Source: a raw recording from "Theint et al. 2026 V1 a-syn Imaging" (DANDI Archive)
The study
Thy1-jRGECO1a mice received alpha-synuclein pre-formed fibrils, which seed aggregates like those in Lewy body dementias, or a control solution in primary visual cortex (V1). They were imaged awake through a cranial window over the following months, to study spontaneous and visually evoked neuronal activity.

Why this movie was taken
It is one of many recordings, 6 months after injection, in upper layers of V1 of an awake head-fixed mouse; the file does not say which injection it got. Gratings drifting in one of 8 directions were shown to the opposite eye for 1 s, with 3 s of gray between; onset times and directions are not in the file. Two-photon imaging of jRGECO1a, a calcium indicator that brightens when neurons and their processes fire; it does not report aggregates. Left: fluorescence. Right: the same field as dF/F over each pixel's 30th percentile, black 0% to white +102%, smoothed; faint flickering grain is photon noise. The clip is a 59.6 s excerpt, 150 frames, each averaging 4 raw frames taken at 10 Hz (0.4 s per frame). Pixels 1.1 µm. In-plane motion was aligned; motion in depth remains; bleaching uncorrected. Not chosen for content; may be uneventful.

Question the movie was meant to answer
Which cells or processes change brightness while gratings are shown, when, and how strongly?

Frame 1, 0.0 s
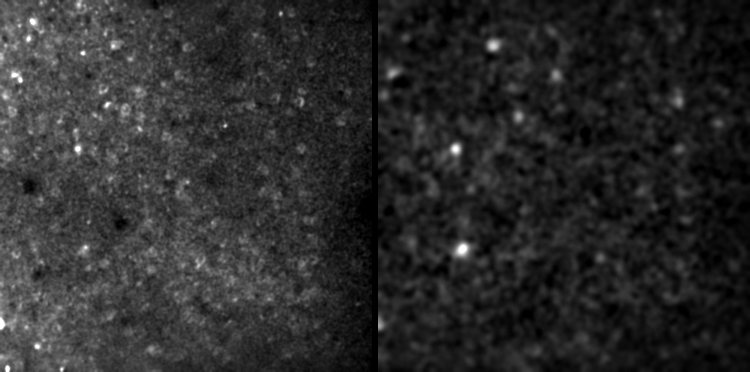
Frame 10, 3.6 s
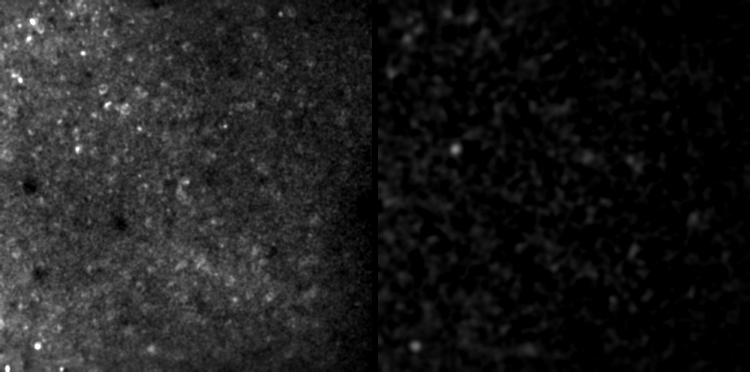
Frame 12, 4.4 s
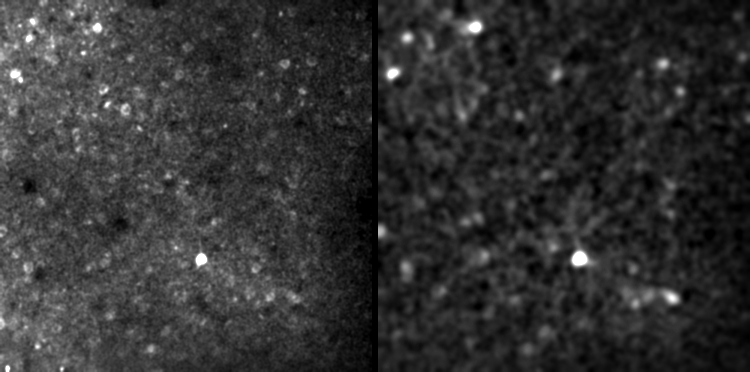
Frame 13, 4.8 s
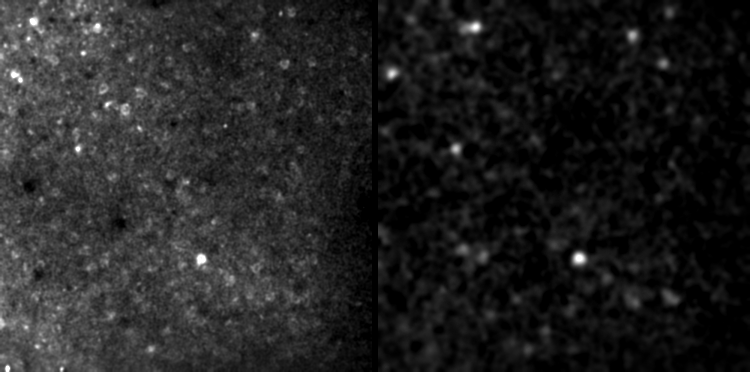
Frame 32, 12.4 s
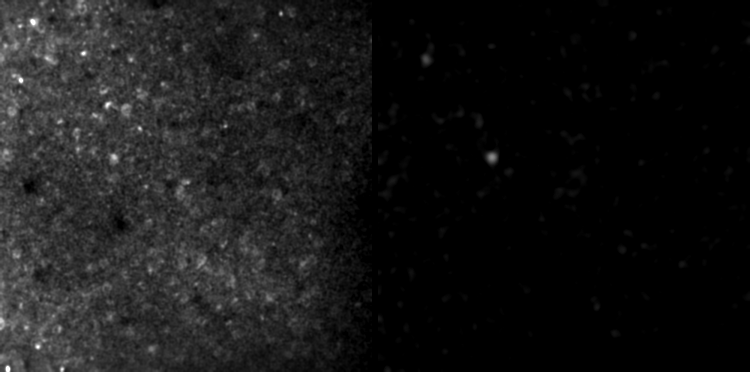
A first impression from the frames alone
Activity patterns may repeat at exactly 32 s, eight grating cycles, as a fixed repeating order of eight directions would produce. Frames: at least six sites active at 18.8 s (top soma, a source beside it nearer the corner, a soma above mid-field, the compact source left of mid-field, a source low on the far side, the lower-corner source) are active again at 50.8-51.6 s. The corner pair fires at 2.8 and 34.8 s and at 14.8 and 46.8 s. The top soma is the main source at 6.8 s and strong at 38.8 s. One mid-upper source and the source left of mid-field appear at 0.0 and again at 32.0 s. All of these pairs are about 32 s apart. Background: there are 8 directions and 4 s per trial. Inference: directions may have been shown in a fixed or strongly constrained order, which would make the stimulus sequence partly recoverable without the log. The notes report multiples of 4 s but not a special role for 32 s. The burst cell of 4.4 s is a further test, because a strong low soma fired at 36.4 s and its identity was not compared.

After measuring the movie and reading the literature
Grating directions were probably shown in repeating order
In two recordings of one mouse, groups of visual-cortex neurons replay the same response every eight gratings (32 s), which very probably means the directions were shown in one fixed repeating order; this is a feature of the stimulus programme, not of the brain or the disease.

Two tests that would settle this could not be run: reading the stimulus log, and checking lags of 16 and 24 trials in the full recording. The clip holds under two eight-trial cycles.

Visual-cortex neurons respond to some grating directions and not others. If order is random, the set of active cells should recur irregularly. In the main movie it recurs on schedule. Similarity between population patterns peaks at exactly 32 s (0.106; next whole-cycle lag 0.060). All 7 of 7 trial pairs eight apart are among the most similar, and none of 800 shuffled orders matches this even when the trial phase is left free. For 6 of 7 later trials the best match in the first cycle is the trial eight before. It is a population effect: 76 of 300 sources have 32 s as their best lag, against 30 expected. Of the first reader's sites, 3 of 7 show it clearly, and the 4.4 s burst cell did not repeat.

A different field of the same mouse repeats it. Two of three other mice do so weakly, one not significantly without temporal filtering, and one not at all. The black-screen movie does not (p = 0.14). In two other grating movies 32 s is not the top frame-level lag. I therefore claim the fixed order firmly only for the two mouse-904 grating recordings.

Trials three or five apart are also more alike than other non-matching trials in 4 of 5 grating movies. Three and five mirror each other modulo eight, as a jump of 3/8 of a circle per trial would give. That is inference: this ring order is best in only 2 of 4 movies and near the top in the others, the slot four away is not similar as orientation tuning would predict, and an irregular order with opposite-direction pairs remains possible.

Could processing produce it? Averaging four frames makes a cycle exactly ten frames, but that applies to every whole-cycle lag and to the black-screen movie. The high-pass lowers short lags; without it lag 8 stands, while the main movie's lag-3/5 result weakens to p = 0.042. Brightness and focus also correlate at 32 s in the main movie (0.44, 0.32), but regressing them and image shift out leaves the peak. The excerpt limits the number of repeats, not their place.

The explanation is mundane: a fixed stimulus script. The record states no order, and the unread Methods may. Nearest opened paper, PMC10849505, shows fixed grating sequences reshape V1 responses over days; no such effect was tested here. Nothing here bears on alpha-synuclein.

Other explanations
1. Block randomisation (each direction once per 8 trials, reshuffled): about 0.04. Simulation: 5 or more of 7 same-slot matches occurs in 0.1% of orders and 6 or more in 0 of 50,000; decoding gave 6/7 and 5/7, but decoding is noisy, so this is strong, not exact. For the weaker movies (3/7, 2/6) block randomisation is not excluded by decoding alone.
2. Fully random order: about 0.02 for mouse 904; shuffles reject it.
3. Motion, focus or brightness rhythm: about 0.02. Against my reading: in the main movie mean brightness has autocorrelation 0.44 and focus score 0.32 at 32 s. For it: the lag-8 mean stays at 0.063 after regressing these out, next-highest lag -0.008, though stimulus-driven brightness would itself repeat.
4. Chance recurrence of spontaneous ensembles: below 0.02; same mouse with black screen p = 0.14.
5. Repeated or spliced frames: no near-identical neighbouring frames; frames 32 s apart correlate at most 0.39.
6. Lag-3/5 likeness as same-orientation, opposite-direction pairs in an irregular fixed order: about 0.25. Neither possible pairing is favoured consistently; main and rec_16236101 lean opposite ways, with 2-4 trial pairs per link and no common starting slot.

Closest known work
Nearest opened: PMC10849505 (passages): fixed four-grating sequences shown over days change mouse V1 layer 2/3 responses. Same: fixed grating order, two-photon, V1. Differs: order was the deliberate manipulation, 250 ms elements without gray between. What is left as new is only the recovery of an unlogged order in this dataset from activity.
PMC6181368 (passages): Thy1-jRGECO1a mice, V1, 8 grating directions, tuned responses; the passages returned give no presentation order and no order recovery.
PMC8643497 (passages): alpha-synuclein fibril mice, awake two-photon imaging of somatosensory cortex; no gratings in the passages returned.
PMC11499870, PMC8397766 (search openings only, not opened): orientation drift and stability in V1.

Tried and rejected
Comparing slots across sessions of mouse 904 failed: the two grating fields do not register. Matching trial-similarity matrices between movies by absolute trial number gave positive correlations at many shifts and no unique one, so a common starting direction is not shown. Trial vectors with pre-stimulus subtraction were too noisy. The first ROI script crashed and was rerun. Cross-validated tuning was flat in rec_16236101 (preferred slot 0.05, ring neighbours 0.00) and in rec_16235768 and black screen. In rec_16236101 lag 8 was best in only 20% of random 100-source subsets (76% in rec_16235802, 99-100% in mouse 904).

